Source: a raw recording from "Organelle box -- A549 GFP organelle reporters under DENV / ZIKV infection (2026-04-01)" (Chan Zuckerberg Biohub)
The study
Live human A549 lung adenocarcinoma cells, each well carrying one GFP-tagged organelle marker (SEC61B, TOMM20, EEA1 or CLTA), were imaged in 3D every 6 hours on a spinning-disk confocal in uninfected, dengue-infected and Zika-infected wells.

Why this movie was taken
It is one field of many in a systematic collection pairing organelle markers with infection conditions, not chosen for what it shows. This is a dengue well (B4). Left: GFP-tagged TOMM20, marking the mitochondrial outer membrane, as a maximum projection that may not span the cells' whole depth (gamma 0.7, fixed contrast; brightest parts can saturate). Right: one plane of label-free phase reconstructed from brightfield. Scale 0.352 µm per pixel. Four frames, at 0, 6, 12 and 18 h after the first; filming began a few hours after virus was added, exact delay and dose not given. No channel reports which cells are infected. Cells can move, divide or detach unseen between frames. No correction for bleaching, drift or focus. Uninfected and Zika fields with this marker exist for comparison; fields of one well may overlap and are not independent replicates.

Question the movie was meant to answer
Over 18 h in a dengue-infected well, do the distribution, shape or brightness of mitochondria, or the cells' number and appearance, change, and if so how?

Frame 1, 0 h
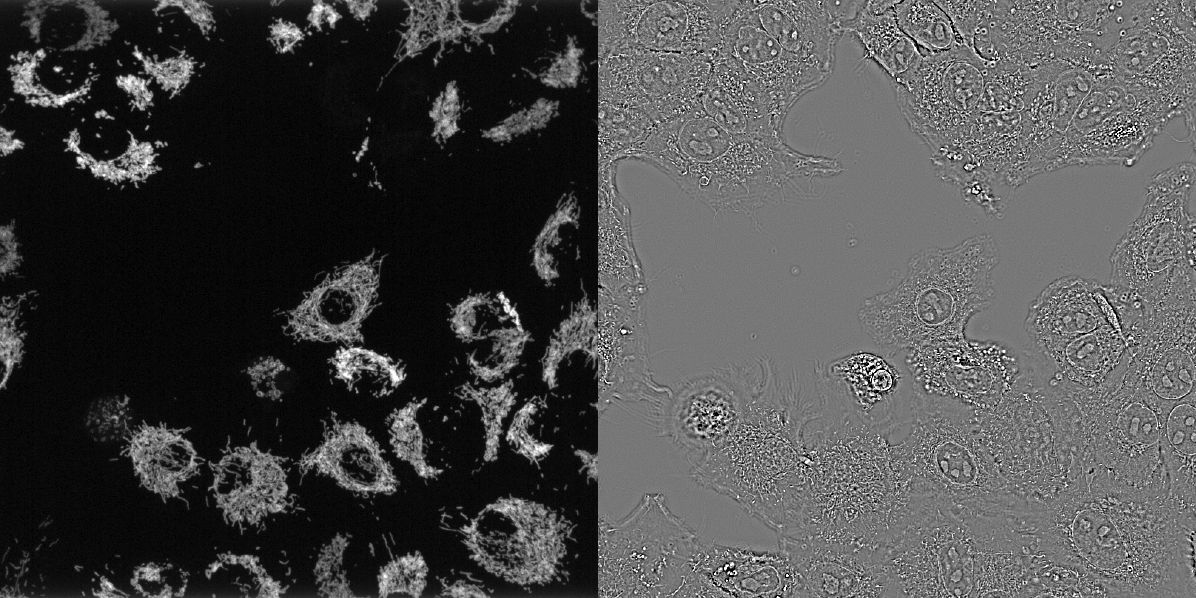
These A549 cells, from a lung epithelial tumour line, grow as flat, adherent islands with open ground between them. Their mitochondria normally fuse, divide and travel along microtubules, so the network's shape reflects both the balance of fusion and fission and the transport. TOMM20-GFP marks the outer membrane, where that machinery acts. Dengue replicates on remodelled ER, which contacts mitochondria. In other work its NS4B protein has been reported to elongate mitochondria [PMC6288372], while its protease cleaves mitofusins in A549 cells, impairing fusion and favouring fragments [PMC4696832], so change could go either way.

At this start most cells look viable: they are spread, with clear nuclei and nucleoli in phase, and their mitochondria are mainly threads. They already differ from one another. Some cells surround the nucleus with an open web of long tubules, while others pack shorter, denser mitochondria into a crescent on one side. Cell shape, cell cycle or early infection could each produce that. A few intact, spread cells at the edge of the upper right island show almost no TOMM20, so they probably do not express the tag. One shrunken, granular, vacuolated cell near the centre has dim mitochondria rounded into small rings, the outline expected of swollen organelles, so it is probably dying. A second rounded, granular cell nearby is dimmer still and also holds scattered dots and small rings, so it is probably failing in the same way. Since infection is unmarked and virus was added only hours ago, neither can be attributed to dengue.

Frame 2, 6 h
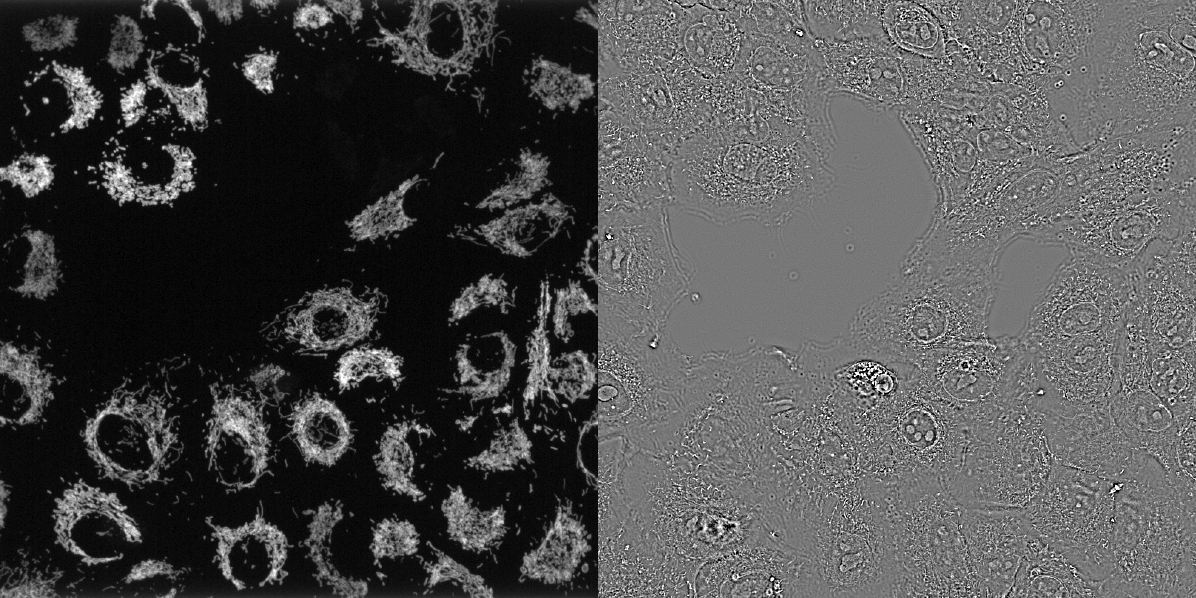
The cells are spreading and migrating into the open ground. The islands have advanced from several sides, and a bridge of cells now splits the remaining gap into one large and one small opening. Actin-driven protrusion at the free edges probably powers this, and division could add cells unseen. Such vigorous spreading argues against widespread early toxicity.

Mitochondria are rearranging with cell shape. The central cell beside the gap has lost its pointed outline but keeps its long tubules, while a neighbour below has drawn its network into a compact ring around the nucleus. A stretched cell on the right aligns its mitochondria with its long axis, as expected if they follow microtubules. Near the upper left, a cell's crescent now looks more like short beads, suggesting local fission or swelling, but there is no field-wide fragmentation.

The shrunken cell persists, still dim and with some rings, so its decline is slow. The other rounded cell is no longer identifiable; it may have detached, moved or respread.

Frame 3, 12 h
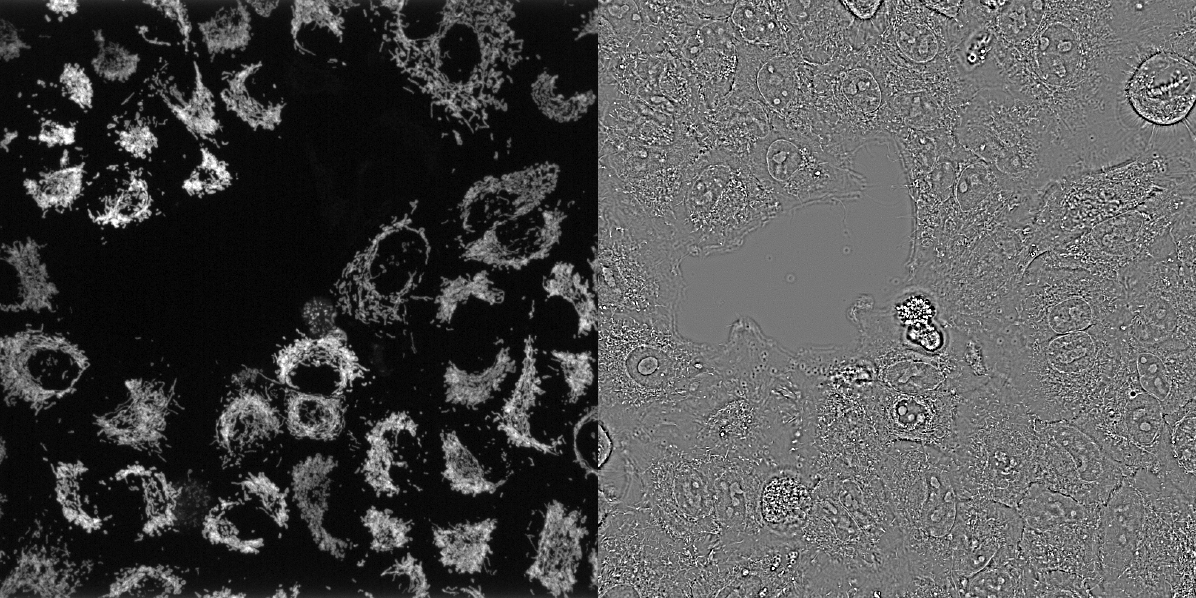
The monolayer is still growing and closing even as a few cells fail. Migrating cells have sealed the smaller opening, and the larger one has lost about 30% of its area since 6 h. At the upper right a cell has rounded up with a bar across its middle, very probably metaphase chromosomes, so cells here still reach mitosis. Its TOMM20 forms a crescent mostly on one side of the bar, so the dividing cell keeps its mitochondria clear of the chromosomes.

In the upper-left island, the beaded crescent has been replaced by several compact, bright networks, some clearly threadlike. Two belong to neighbouring cells at the free edge, each with its own nucleus, and may be daughters, though division was not seen. The beading I suggested as fission or swelling therefore did not spread through the island. At the upper right, a large web appears to have loosened into shorter pieces, but most cells keep tubules.

More granular, rounded cells are present: a refractile pair beside the gap with dim, punctate TOMM20, and one lower down with fine dots in a faint haze. These are probably dying; part of the dimness may be their height. A granular body with dim, broken TOMM20 still sits within a few micrometres of the original shrunken cell's place and is probably that cell, now overlapped by its neighbours. Dengue remains only one possible cause.

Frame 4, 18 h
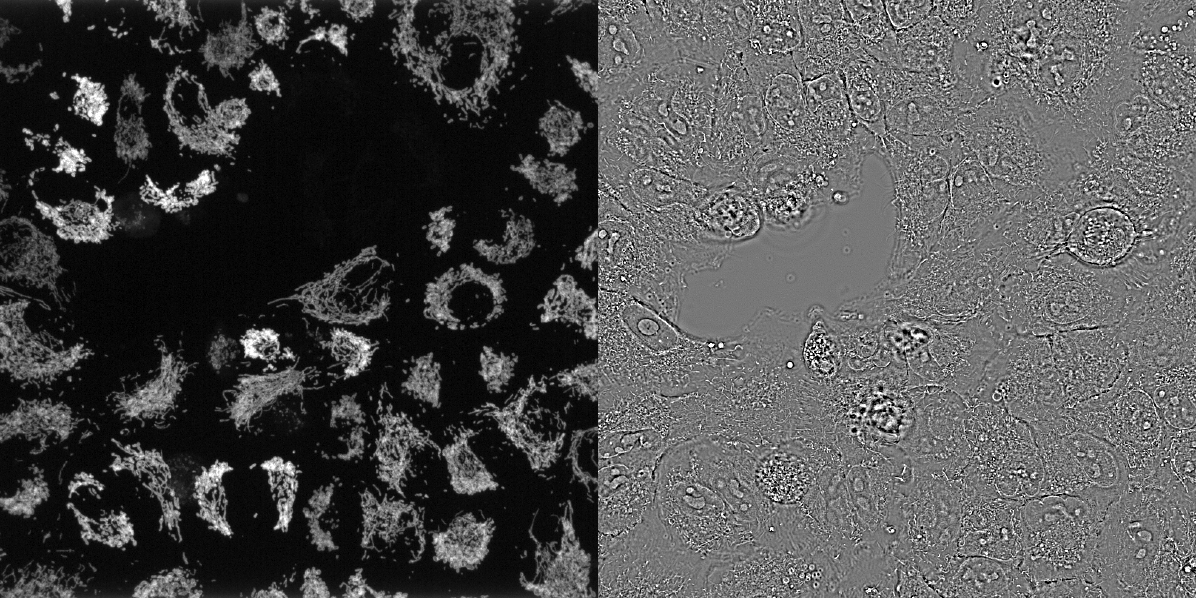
More cells are failing while their neighbours keep their mitochondrial networks. Granular, rounded cells have increased to about six, most of them clustered around the gap, and they show only dim TOMM20 dots within a diffuse haze. Sharp dots in several of them point to fragmented mitochondria rather than focus alone, so they are probably dying. The one lower down has persisted since 12 h, so this decline is slow. An oval, granular cell at the lower edge of the gap, also dim, may be the shrunken cell of the earlier times.

The layer nevertheless keeps closing. The gap has lost about another third of its area, a proportion similar to the previous interval, though less ground in absolute terms. On the right a rounded cell with a crisp border and retraction fibres holds TOMM20 in a crescent beside a central cleared area, very like the earlier mitotic cell, so division probably continues. That earlier mitotic cell is gone from its place, and two compact networks close by could be its daughters.

Living cells still remodel. The central cell has drawn its web into a point with long tubules trailing out, and one below has bundled its tubules in parallel, as polarising cells would along microtubules.

Over 18 h, cells spread, reshaped and in a minority rounded up, without obvious uniform mitochondrial elongation, fragmentation or dimming. Late dengue damage would fit the failing cells, but so would crowding, nutrient depletion or imaging stress, and this field alone cannot decide.

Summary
A549 cells crawl out, probably on actin-driven edges, and divide to cover open ground, while fusion, fission and microtubule transport would continually reshape their mitochondria. At 0 h, separate islands contained mostly healthy cells, with TOMM20 marking threadlike webs or denser crescents; two granular cells already had dim, dotted or ring-shaped mitochondria. By 6 h the cells had spread and joined, splitting the open ground in two, and mitochondria followed the changing cell shapes. One upper-left cell looked beaded. By 12 h the smaller opening had closed, a rounded cell with a probable metaphase plate showed that cells still cycled, and more granular, rounded cells had appeared. By 18 h open ground had fallen from about a quarter of the field to about 5%, and about six granular, rounded cells were present. A further crisp-bordered round cell at the right was probably mitotic. Most remaining cells kept threadlike networks, many of them compact in the crowded layer.

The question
Partly. Between 0 and 18 h the visible networks became more numerous and often more compact, tracking cell spreading, crowding and polarity. Typical TOMM20 brightness within the networks fell only about 5%, and tubules persisted in most cells at every time. Beading or shorter pieces were evident by eye in only a few cells (6 and 12 h). The layer closed through migration and probably division, no less completely than in two uninfected fields, where open ground fell from about 30% to 6–12%. Granular, rounded cells with dim TOMM20 increased at 12 and 18 h. At 18 h the two uninfected fields held at most one comparable shrunken cell each, while three other dengue fields also held some, so an excess of failing cells fits dengue. It is not proof: the uninfected fields share one well, fields of a well are not independent, and infected cells are unmarked. Networks in the living cells looked much like those of the one uninfected field with TOMM20. Dim signal in rounded cells may partly reflect their height.

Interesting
First, several cells bordering the upper right of the gap look intact in phase but show almost no TOMM20, from 0 h onward. The absence was there at the start, so it is not a loss during filming. They are flat and beside sharply imaged neighbours, so a non-expressing or silenced lineage is more likely than cells outside the projection or loss of mitochondria. I am sure of the dark patch, less so of its cause. A mitochondrial dye or TOMM20 antibody would tell.

Second, the large upper-right web, beside two nuclei by 12 h, appears to loosen into shorter pieces and was still spread at 18 h. This may be fission in a large, perhaps binucleate or infected cell, two overlapping cells, or simply stretching. My confidence is low, because the length of its tubule segments barely changed. Minute-scale imaging, DNA staining and viral antigen staining would separate these.

Third, failing cells stay granular and vacuolated for hours: one from 12 to 18 h, and the shrunken cell near the centre from 0 to 6 h, probably to 12 h and perhaps 18 h. Slow, vacuolating death is possible; I am moderately sure of the persistence, not of the mechanism. Caspase and membrane-integrity reporters, with viral staining, would test it.

